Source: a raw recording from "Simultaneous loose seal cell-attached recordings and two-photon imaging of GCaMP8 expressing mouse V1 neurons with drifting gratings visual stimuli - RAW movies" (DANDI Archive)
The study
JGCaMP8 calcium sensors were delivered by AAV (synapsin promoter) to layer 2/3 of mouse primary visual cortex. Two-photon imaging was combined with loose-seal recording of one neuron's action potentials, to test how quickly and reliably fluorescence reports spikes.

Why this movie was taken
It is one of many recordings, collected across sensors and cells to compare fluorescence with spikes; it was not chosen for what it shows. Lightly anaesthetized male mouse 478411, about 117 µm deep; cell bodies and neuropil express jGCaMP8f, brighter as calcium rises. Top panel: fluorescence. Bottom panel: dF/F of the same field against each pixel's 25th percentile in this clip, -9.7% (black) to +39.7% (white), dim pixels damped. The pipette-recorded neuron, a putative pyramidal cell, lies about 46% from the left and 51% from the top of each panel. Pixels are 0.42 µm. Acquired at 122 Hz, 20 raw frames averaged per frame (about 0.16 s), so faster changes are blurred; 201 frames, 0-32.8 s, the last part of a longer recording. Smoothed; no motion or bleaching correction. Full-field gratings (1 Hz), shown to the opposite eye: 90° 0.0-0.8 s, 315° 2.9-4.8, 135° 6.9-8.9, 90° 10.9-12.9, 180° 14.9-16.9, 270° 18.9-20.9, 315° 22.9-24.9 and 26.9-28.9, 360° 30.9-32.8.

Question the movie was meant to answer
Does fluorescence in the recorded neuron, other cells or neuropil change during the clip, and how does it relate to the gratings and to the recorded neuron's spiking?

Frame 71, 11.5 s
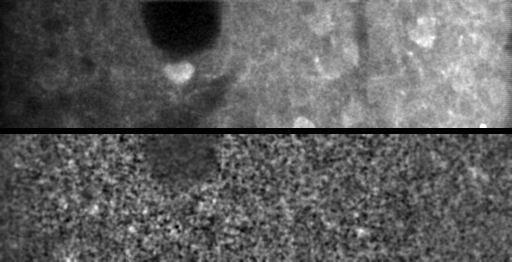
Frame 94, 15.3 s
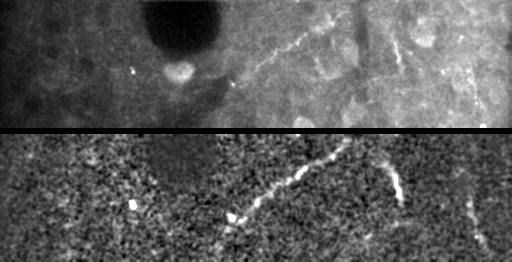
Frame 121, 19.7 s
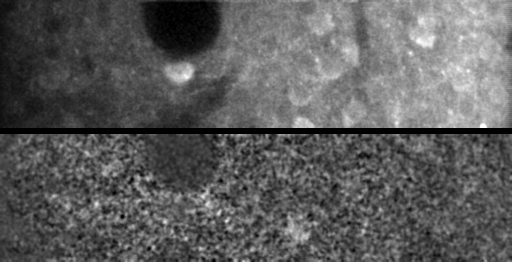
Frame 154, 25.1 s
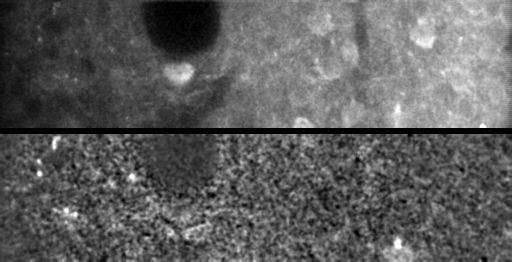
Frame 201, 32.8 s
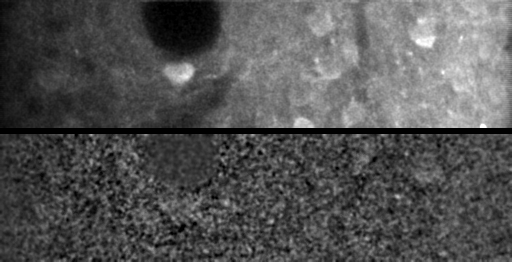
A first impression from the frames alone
The same constellation of puncta fires as a unit after several gratings end. Seen: 21.5 and 29.8 s show nearly the same set of puncta on both sides of the large vessel and near the far bright soma. One punctum in the dim neuropil recurs at the same place at 9.3, 10.2, 21.5, 25.3, 26.2 and 29.8 s, always in a gap. It is not evident in the sheet frames during gratings, nor in the gaps at 13.9 and 17.7-18.7 s. Inference: boutons of one widely branching axon, or a locked group, signalling offset, rebound or the uniform screen. Lasting up to about a second with a fast sensor implies continued firing. The fixed constellation across most of the field is hard to explain by noise or local movement.

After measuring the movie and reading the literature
Scattered axon dots light together after gratings end
In one recording of mouse visual cortex, nine tiny bright dots spread over about 170 micrometres, probably swellings on one or a few nerve fibres, all lit up together about a second after four of eight moving-stripe stimuli ended, though whether the ending itself triggered them is unproven.

What cannot be shown comes first. Cell type, axonal identity and the role of grating offset are untested; they need the full recording, varied grating and blank durations, and tracing. Timing also met one unfavourable result: with the window fixed on the first 13 s and tested on 13-28.9 s, the phase-randomised test gives p 0.008 but the circular-shift test p 0.07.

The observation itself holds. Compact puncta light together at 21.5 s and again at 29.5-30.0 s, and disappear between. All nine core puncta were active after four of eight grating offsets, six after one, none after three. Ten puncta chosen from the last event alone reappeared as 7, 8 and 10 of 10 in the three other strong events, and 0 of 10 in two silent gaps. The set is not perfectly fixed: three puncta took part unequally.

They co-activate more than a shared stimulus requires. Mean pairwise correlation is 0.72, and 0.66 after the average response over the 4-s cycle is removed; whole-cycle shuffles leave 0.16. It does not fall with distance over 167 um. Boutons of one axon are commonly grouped by such correlations (PMC8572142). I infer one axon or a few; brightness patterns that change between events keep a second axon possible.

Averaging and display do not explain it. Co-activation is present in the fluorescence panel, without the dF/F step: mean r 0.54 against at most 0.03 for random sets. Sharpness and static bright puncta do not follow; a vertical-shift correlation of -0.30 is noted, but shifts have SD under 0.1 px. Averaging 20 frames does hide order within 0.16 s. The excerpt, eight offsets in 33 s, limits the timing claim.

Strong bouts peak 0.75-1.01 s after offset while neuropil falls, so this is not a general rebound. Against offset as the trigger: three offsets were followed by no strong response; 315 deg gave one failure and two full events; six of nine puncta were already active before the 270 deg offset. Fixed 2-s gratings and blanks leave onset timing and an entrained rhythm open. Suppression during gratings is inconsistent: three of eight below the quiet level, three above.

It repeated in 0 of 5 other movies, where the same scan found grating-active puncta. The source-paper passages read concern cell bodies and do not report it. Nearest known are correlation-grouped thalamic boutons with rare suppressed-by-contrast members and blank-preferring VIP cells. What is left as new is one example of a co-active group with delayed bouts after some gratings.

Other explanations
1. Spontaneous or slow-rhythm bouts that fell in gaps: 0.3. For: four strong bouts only; three of eight offsets silent; 315 deg gave one failure and two full events; 6/9 puncta active before the 270 deg offset; held-out circular-shift p 0.07. Against: five gap peaks within about 0.1 s of one cycle phase; held-out phase-randomised p 0.008.
2. Timing from onset, before the next grating, or an entrained 4-s rhythm: 0.25. Not separable, as gratings and blanks are both fixed at 2 s.
3. Several axons with a common drive: 0.3; supported by checks.
4. Global rebound: <0.05; neuropil falls as the puncta fire, zero-lag r 0.00.
5. Movement, focus, display, averaging or noise: <0.03. Against: shifts, sharpness and static puncta do not follow, and co-activation is present in the fluorescence panel. The y-shift correlation of -0.30 is the one mild signal for it.
6. Suppression then rebound: undecided. Three of eight gratings lie below the quiet-gap mean of -0.33 (-0.48 to -0.56), two near it and three above it (-0.05, 0.15, 0.52).
7. Spines or cut dendrites of one cell: 0.1; compact, discontinuous spread fits axon better, no anatomy seen.
Rivals overlap, so these do not sum to one.

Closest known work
PMC8572142 (passages opened), nearest: thalamic boutons in mouse V1, 50-400 um deep, grouped by correlated activity into putative single axons with near-identical responses; rare suppressed-by-contrast boutons, data not shown. Left as new: one unlabelled co-active group with bouts after some grating ends; no post-offset bouts in the passages read.
PMC7591255 (passages opened): VIP cells suppressed by high-contrast full-field gratings, large model weights for blank and low contrast. Differs: cell bodies, no post-offset bouts in the passages read.
PMC4537103 (passages opened): L2/3 reactivation hundreds of ms after a brief grating flash, about 2 s long. Differs: awake, and late LFP not evident for flashes over 200 ms.
PMC12369306 (passages opened): rebound after optogenetic inhibition in anaesthetised V1.
PMC8918919, PMC5946730 (passages opened): no match.
PMC8655498 (abstract only): responses when gratings unexpectedly stop.

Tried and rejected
Drift, focus and static-puncta explanations. dF/F display as the cause of co-activation. Global neuropil rebound. Shared stimulus locking as sole cause of the correlations. A strict direction rule. An exactly fixed set and a strict single time course, both mildly violated. Offset-locked puncta in the other five movies. A punctum at (267,86) also lights beside an active soma at 20.7-20.8 s and may be mixed.

